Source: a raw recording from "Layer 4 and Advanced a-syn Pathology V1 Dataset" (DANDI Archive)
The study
Alpha-synuclein preformed fibrils, which seed Lewy-like aggregates, were injected into mouse primary visual cortex (V1), and neuronal calcium was imaged there in vivo, in layer 4 at 3-6 months or at an advanced stage about 11-13 months after injection.

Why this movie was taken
It is one of many runs collected to follow V1 activity; nobody chose it for what it shows. Live Thy1-jRGECO1a mouse 1232, 12 months after injection; the file does not say whether it got fibrils or was a control. Two-photon imaging of jRGECO1a, a red calcium indicator in excitatory neurons that brightens when they fire; it does not label aggregates. The run is labelled DG, read as drifting gratings; stimulus times are not stored. Left: fluorescence, fixed contrast. Right: dF/F in the same field against each pixel's 30th percentile in this clip, black 0% to white +34%; fine speckle is noise, embossed edges are motion. Clip 0-59.6 s, 150 frames, 4 raw frames (10 Hz) averaged each, smoothed in time and space, rigidly aligned; brief events are blurred. No bleaching correction; scale not recorded.

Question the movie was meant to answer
Which cells in this field change in calcium during the run, when, and how strongly?

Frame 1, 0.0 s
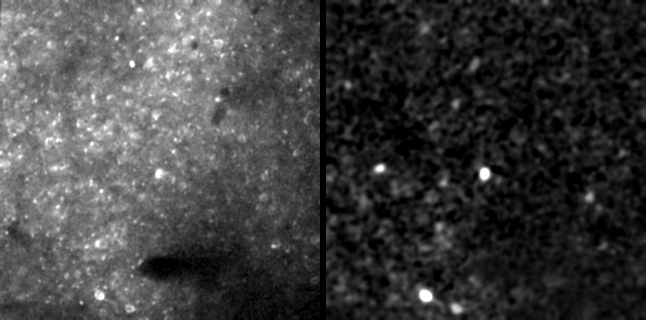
Excitatory neurons of mouse visual cortex are at work here in a living brain, within a mesh of dendrites and axons that also carries jRGECO1a and gives the diffuse glow. When a neuron spikes, voltage-gated channels admit calcium, the sensor binds it and brightens, then fades over some hundreds of milliseconds as calcium is cleared. Visual cortical neurons are typically tuned to orientation and direction, so gratings should recruit different small subsets in turn; without stimulus times, the run can show who is active but not tuning. Aggregated alpha-synuclein could disturb this activity, but the animal's treatment is unknown and aggregates are unlabelled.

At the start, activity is sparse. Two compact, soma-sized sources, one near the field's centre and one below and left of the large vessel shadow, are already at or above the +34% ceiling, and a third to the left of the central one is nearly as strong. A ring-shaped soma beside the lower cell and another to the right of centre are weakly raised. These cells probably fired just before or during this first average. Most other cells sit near baseline, including a very bright spot in the upper field, so raw brightness alone does not mean firing. The dark patches are probably blood vessels, which lack indicator and shade tissue beneath.

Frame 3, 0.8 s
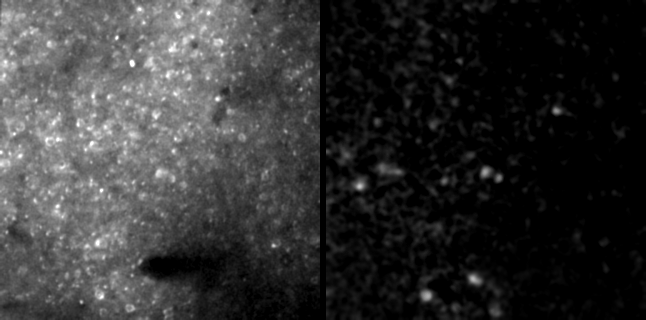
The first neurons to light up are now falling quiet while a few others rise, so the active set is changing within a second. The central cell and the one below and left of the vessel shadow stay bright at 0.4 s, then drop well under the ceiling by 0.8 s. The left cell fades sooner, and the two weakly raised cells return close to baseline. This fits spiking that stopped, followed by calcium clearance.

Meanwhile, a source at the lower edge of the vessel shadow climbs at both steps, and one just below the fading left cell becomes distinct at 0.8 s; both probably reflect new firing. A short streak beside the left cell may be a neurite.

The background also dims by about 4%, by a similar amount in dim and bright tissue, and the vessel shadow darkens with it. Blood carries no indicator, so this part is probably stray light going off, perhaps from the stimulus screen, rather than falling calcium or a depth shift. It is too small to explain the somatic decays. The new spot beside the small upper vessel lies on a vessel edge, so it remains uncertain.

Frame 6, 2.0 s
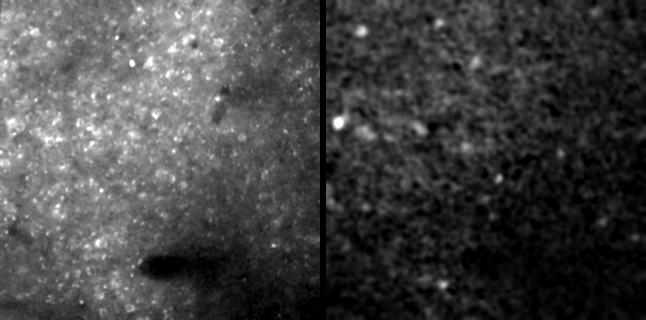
Activity has moved to a different set of neurons, as expected if inputs recruit small groups in turn, although no stimulus can be tied to it. The central and lower-left cells finish decaying by about 1.6 s, and the cell at the lower edge of the vessel shadow dims too, so its rise was brief. A small source beside the central cell surges to the ceiling at 1.2-1.6 s and is well down by 2.0 s, consistent with a short burst followed by calcium clearance.

New firing probably begins on the left and above: a source near the left margin appears at 1.6 s and reaches the ceiling at 2.0 s, its soma also brightening in raw fluorescence, while an upper-left cell climbs alongside. Another upper cell peaks near 1.6 s.

The neuropil rises gradually, most on the left and above. Shared activity in axons and dendrites could do this, but embossed edges show tissue movement, so a depth change remains possible.

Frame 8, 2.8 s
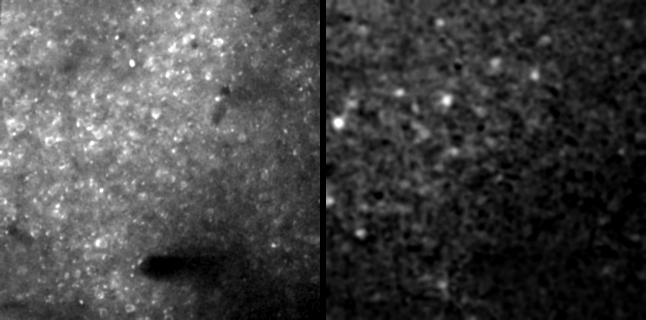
The set of active neurons turns over again, but the left-margin cell stays at the display ceiling through 2.8 s. More than 0.8 s of clipped signal fits repeated spiking or a large calcium load that is still clearing, and the ceiling hides which. A faint extension above and to its right ends in a spot that strengthens by 2.4-2.8 s, perhaps a dendrite filling with calcium or a neighbouring cell.

Other cells decay: the burst beside the central cell is over by 2.4 s, and the upper-left cell fades mostly between 2.4 and 2.8 s. Two sources right of the left-margin cell strengthen sharply at 2.4 s, and the more central one goes on to the ceiling by 2.8 s while its partner holds level, so they probably belong to newly recruited cells. Weaker spots appear only at 2.8 s, in the upper field and at lower left.

The neuropil stays raised, changing by less than 1% between 2.4 and 2.8 s, while the vessel interior stays dark. That favours a real, slow rise in shared activity of axons and dendrites, although a small depth change cannot be excluded. The single-frame spots remain uncertain.

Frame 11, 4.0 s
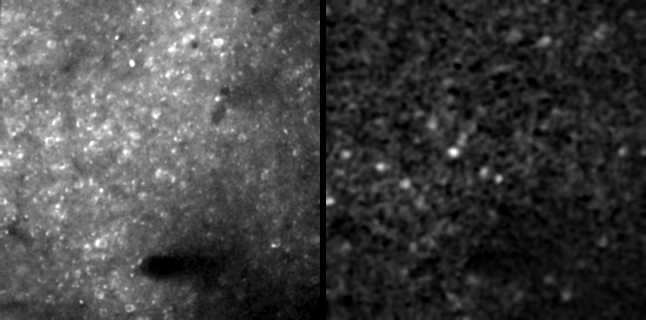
Firing passes to a new set of neurons, now clustered around and left of the field's centre. The left-margin cell falls from the ceiling at 2.8 s to about +22% at 3.2 s and +11% at 3.6 s. Such quick clearance suggests it kept spiking until near 2.8 s rather than slowly draining one large calcium load. The spot above it fades too, which fits its dendrite but does not prove it. The more central cell recruited at 2.4-2.8 s is nearly gone by 3.6 s.

A cell left of centre, already raised at 2.8 s, is at the ceiling from 3.2 to 4.0 s, probably after sustained firing. A faint streak above it strengthens meanwhile, perhaps a dendrite. A ring-shaped upper soma is bright at 3.2-3.6 s but falls faster. Two cells further left emerge by 3.6 s.

A brief glow peaks at 3.6 s, and it appears even inside the indicator-free vessel, so it is probably light from the stimulus screen. It adds only a few percent and cannot make these transients, but their coincidence with it suggests that the cells were visually driven. Neighbours also rise and fall at different times, which neither stray light nor a depth shift alone would produce.

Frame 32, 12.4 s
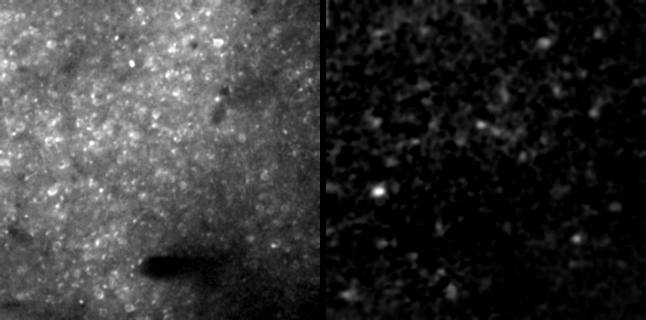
Firing keeps passing between small groups, and some neurons are now re-recruited. The glow seen at 3.6 s, even inside the vessel, returns at 7.6 and 11.6 s, which suggests a visual stimulus cycle of 4 s. A left-edge source peaks around 3.6, 7.2 and 10.8 s, once in each cycle. The pair just right of centre does not act as a unit: the larger central cell is strongest near 6.8 s, while its small neighbour reaches the ceiling at 11.2 s. A cell left of centre is active from 4.4 to 6.8 s and again at 10.4 s.

Other neurons take separate turns. Upper-central, lower-left and bottom-edge cells are bright at 8.0-8.4 s; a left-side cell persists to 8.8 s. An upper soma flashes near 9.6 s. A left-side soma, faint at 11.2 s, passes the ceiling at 11.6 s and is still strong at 12.4 s, brightening in raw fluorescence too, probably after a strong burst.

Around 9.6-10.0 s nearly the whole field drops below baseline, although somata and puncta look as sharp as before. This may be a lull in neuropil activity; a small depth shift is possible but unproven, and weak transients would be masked either way.

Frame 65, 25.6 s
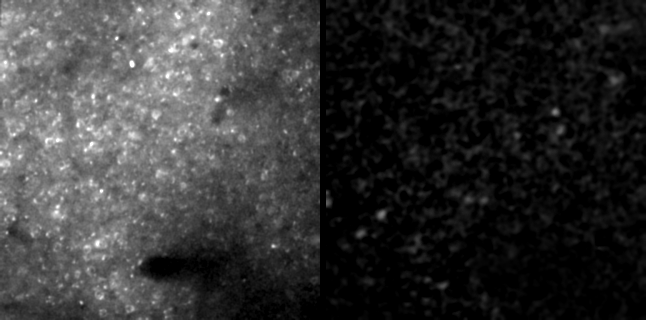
Small groups of neurons still take turns, strongly until about 20 s and then more weakly. A cell just below and left of the vessel shadow bursts to the ceiling at 13.2 s and again at 18.4-18.8 s. The ring-shaped upper soma, active at 3.6 s, is at the ceiling at 15.6 s. At 20.0 s the lower-left, bottom-edge and left cells that were co-active at 0.0 s rise together again, as an ensemble answering the same stimulus would. The screen-like glow recurs every 4 s, and these last two recurrences coincide with it.

From 21 to 25.6 s no transient reaches the ceiling. A small source left of the vessel shadow peaks at 22.0 s, fades by 23.2 s, then brightens at 23.6-24.0 s, suggesting two bouts of firing; the larger cell just above it peaks weakly between them. Cells above the shadow, at lower left and at upper right are brightest at 22.4-22.8 s, and the upper-right one returns weakly by 25.6 s.

The broad rise at 23.6 s is largely the glow. By 24.8 s the tissue has dimmed by about 8% more where it is brighter, yet its fine structure is unchanged, so falling neuropil activity is at least as likely as depth movement. One left-side cell stands out through this dip and peaks at 25.2 s, probably a real transient.

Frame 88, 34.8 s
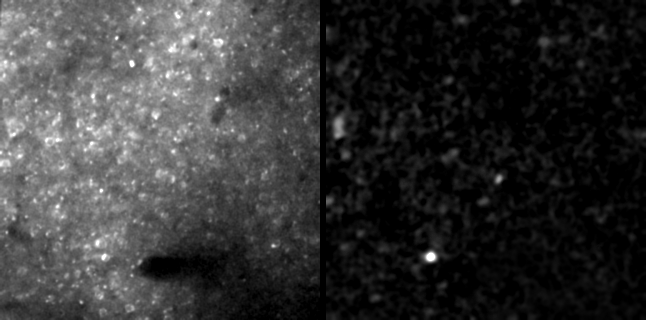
Small groups of neurons still take turns, and firing returns to full strength after the weaker spell at 25.6 s. A cell above the vessel shadow is at the ceiling at 26.8 s; at 27.2-28.0 s the bottom-edge soma, the upper soma and a ring-shaped cell right of the shadow rise strongly together, at the next screen-like glow. The central cell's close neighbour then brightens by itself at 29.2 s.

At 30.8-31.2 s several left-side cells are raised with the central cell. That cell is active from about 30 s, passes the ceiling at 31.6-32.0 s, brightens in raw fluorescence and falls to about +13% by 32.8 s, as a burst followed by calcium clearance would look. The lower-left cell peaks with it at 32.0 s. This pair was also co-active at 0.0 s, and both times fall on the 4 s cycle, which strengthens the case for a repeated stimulus. A weaker cell left of centre is clearest at 32.8 s.

After a quiet stretch around 33.2 s, a new set emerges. A left-margin source builds from 33.6 s and becomes elongated, perhaps a soma with a dendrite or two adjoining cells. A cell left of the vessel shadow is at the ceiling by 34.4-34.8 s, probably bursting, while the central cell's neighbour brightens again without it.

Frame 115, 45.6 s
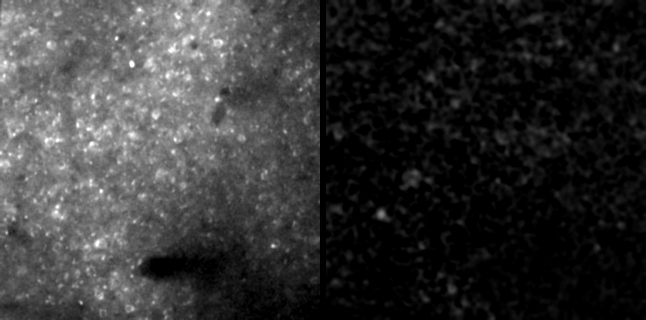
The largest shared recruitment so far sweeps the field at 39.2-40.4 s. About thirty sites exceed +15% over their surroundings at 39.6-40.0 s, more than at any earlier time; the bottom-edge soma and a ring-shaped cell at the upper-right edge reach about +90%, and several upper and left-side cells appear. It accompanies the screen-like glow, but such breadth suggests an added change of state. Locomotion raises visual responses of V1 pyramidal cells [PMC5030095], though behaviour is unrecorded here. The tissue also moves more than at other times, so some spots may have come into focus rather than fired.

Smaller groups act before and after. At 35.2-36.0 s the cell left of centre, the upper soma and the central cell's neighbour repeat the pattern of 3.6-4.0 s, again on the 4 s cycle. A left-side cell is at the ceiling at 41.2-41.6 s, bright in raw fluorescence too, and returns weakly at 45.6 s. The cell left of the vessel shadow returns at 42.8-44.0 s. A source below the shadow peaks near 43.6 s, and an upper cell and a left-side cell near 44.0 s.

The glow returns at 43.6 s, then nearly the whole field falls below baseline at 44.8-45.2 s without losing fine structure. Reduced neuropil activity is therefore a fair reading; depth movement is not required.

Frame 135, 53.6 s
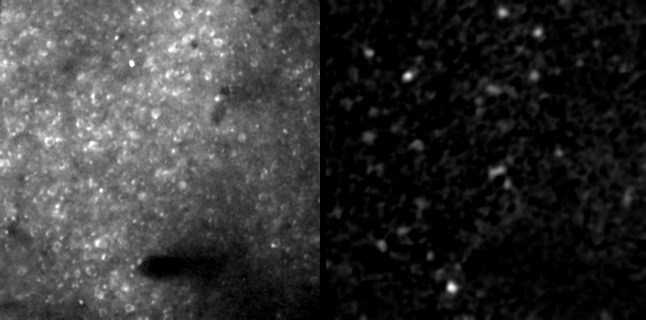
Firing recovers strongly from the weak state at 45.6 s. At 47.2-48.0 s the ring-shaped upper soma and a left-side soma exceed the ceiling, with weaker cells to the right of and beside the vessel shadow. That left-side soma was last this strong at 11.6-12.4 s; both bouts begin near a screen-like glow, so it may answer a stimulus shown only occasionally.

An upper-left cell then stays active unusually long. It rises by 48.0 s, stands out while nearly the whole field dips at 48.4-49.2 s, weakens at 52.4 s, peaks again at 53.2 s and is still bright at 53.6 s. Because calcium clears faster than this, the cell probably spiked repeatedly.

Another left-side soma, faint at 50.4 s, is at the ceiling at 50.8-52.0 s and falls to about +10% by 52.8 s, consistent with a strong burst. The bottom-edge and lower-left cells and a left-margin cell peak around 51.6-52.0 s. The cell just below and left of the vessel shadow does the reverse: bright at 49.6-50.4 s, lost by 51.6 s, back by 53.2 s. An upper-edge source behaves similarly. The tissue shifts sideways slightly around 51.6 s, so movement may contribute to this loss and return. Weaker central and upper sources strengthen by 53.6 s.

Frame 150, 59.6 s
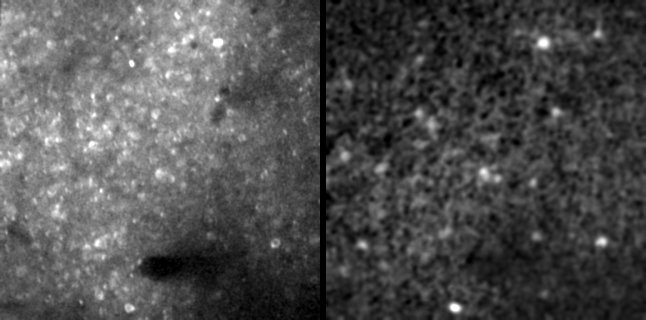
Firing keeps rotating through small groups to the end of the run. A cell near the field's centre is bright at 54.4 s, as the long-active upper-left cell falls silent. At 55.6 s the left-side soma that was strong at 51-52 s is back at the display ceiling; it stays bright through 56.0 s and is gone by 56.8 s. The near-centre cell then fires again, clipped at 56.8-57.2 s and weak by 58.0 s, as a burst and calcium clearance would look. A faint streak reaches from it toward a source just above, which could be its dendrite. That source is the central cell of 0.0 s: it outlasts the burst, and from 58.4 s brightens with its close neighbour, so it is a separate cell.

By 59.2 s an upper soma and a bottom-edge soma fire strongly, both bright in raw fluorescence, and a ring-shaped cell right of the vessel shadow strengthens by 59.6 s. All three also rose together at 27.2-28.0 s.

A broad neuropil rise peaks at 56.0 s and subsides by 58 s. The rise at 59.6 s includes the screen-like glow, which again lights the vessel interior. It adds far less than these somatic transients. Without stimulus times or treatment, neither tuning nor a synuclein effect can be inferred.

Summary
Excitatory neurons in this visual cortex fire in small, changing groups, and several groups recur on a 4 s cycle. Spiking admits calcium, jRGECO1a brightens, and the signal fades as calcium is cleared. A central and a lower-left cell are strongly active at 0.0 s, then fall quiet as a left-margin cell takes over by 2.0-2.8 s. Strong groups follow, for example at 11.6-12.4, 27.2-28.0 and 47.2-48.0 s. The broadest recruitment comes at 39.2-40.4 s, with the clearest tissue movement of the run. By 59.6 s an upper soma, a bottom-edge soma and a cell right of the vessel shadow are strong, and the central cell is raised again.

A brief glow returns every 4 s, at 3.6, 7.6, 11.6 s and so on to 59.6 s. It adds about the same light to dim and bright tissue and appears inside the indicator-free vessel, so it is probably screen light reaching the detector. About 40% of the larger cell transients peak in the fifth of the cycle around it. Between glows the neuropil dims in proportion to its brightness, usually without a change in fine structure, so real neuropil activity explains these dips at least as well as depth movement.

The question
The movie answers this partly. It shows which of the brightest cells change and when: central and lower-left cells (0.0 and 32.0 s), the left-margin cell (2.0-2.8 s), a left-side soma (11.6-12.4 and 47.6-48.0 s), the upper soma (3.6, 15.6, 27.6, 35.6, 47.6 and 59.2 s, more weakly near 12.2, 20.4 and 40.3 s) and the bottom-edge soma (8.0, 20.0, 27.6, 40.0, 51.6 and 59.6 s). Strength is less certain. Strong transients meet or exceed +34%; measured against their surroundings most reach about +30 to +55%, and two reach about +90% near 40 s, but averaging blurs brief ones. Weak cells are ambiguous when the whole field shifts. The 4 s rhythm makes visual driving likely, but stimulus identity is missing, so spike counts, orientation tuning and any synuclein effect cannot be judged.

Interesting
1. Whole ensembles repeat. The pattern near 4 s returns at 16 and 36 s, and that of 0 s at 20 and 32 s, more alike than cell-by-cell shuffling of the cycles produces. The same gratings may have been shown at those times. I am confident of the repeats, moderately of the cause. Recovering the stimulus order, or comparing a run with a blank screen, would test it.

2. Another grating run of this dataset has a 4 s rhythm too, whereas a spontaneous run does not, which supports a stimulus cycle. Neuropil in mouse V1 is visually driven, and more reliably than neighbouring somata [PMC5519560], so part of the broad rise and fall is probably biological. Recording with the screen on but the laser off would isolate the stray light, and imaging depth shifts would isolate movement.

3. One compact upper-field spot stays very bright without transients. jRGECO1a accumulates in lysosomes as bright, unresponsive puncta [PMC4846379], also in Thy1 lines [PMC6181368], so this is the leading explanation. Age-related lipofuscin or an unhealthy, calcium-loaded cell remain possible. Spectral imaging and later histology for lysosomes and phosphorylated alpha-synuclein would help.

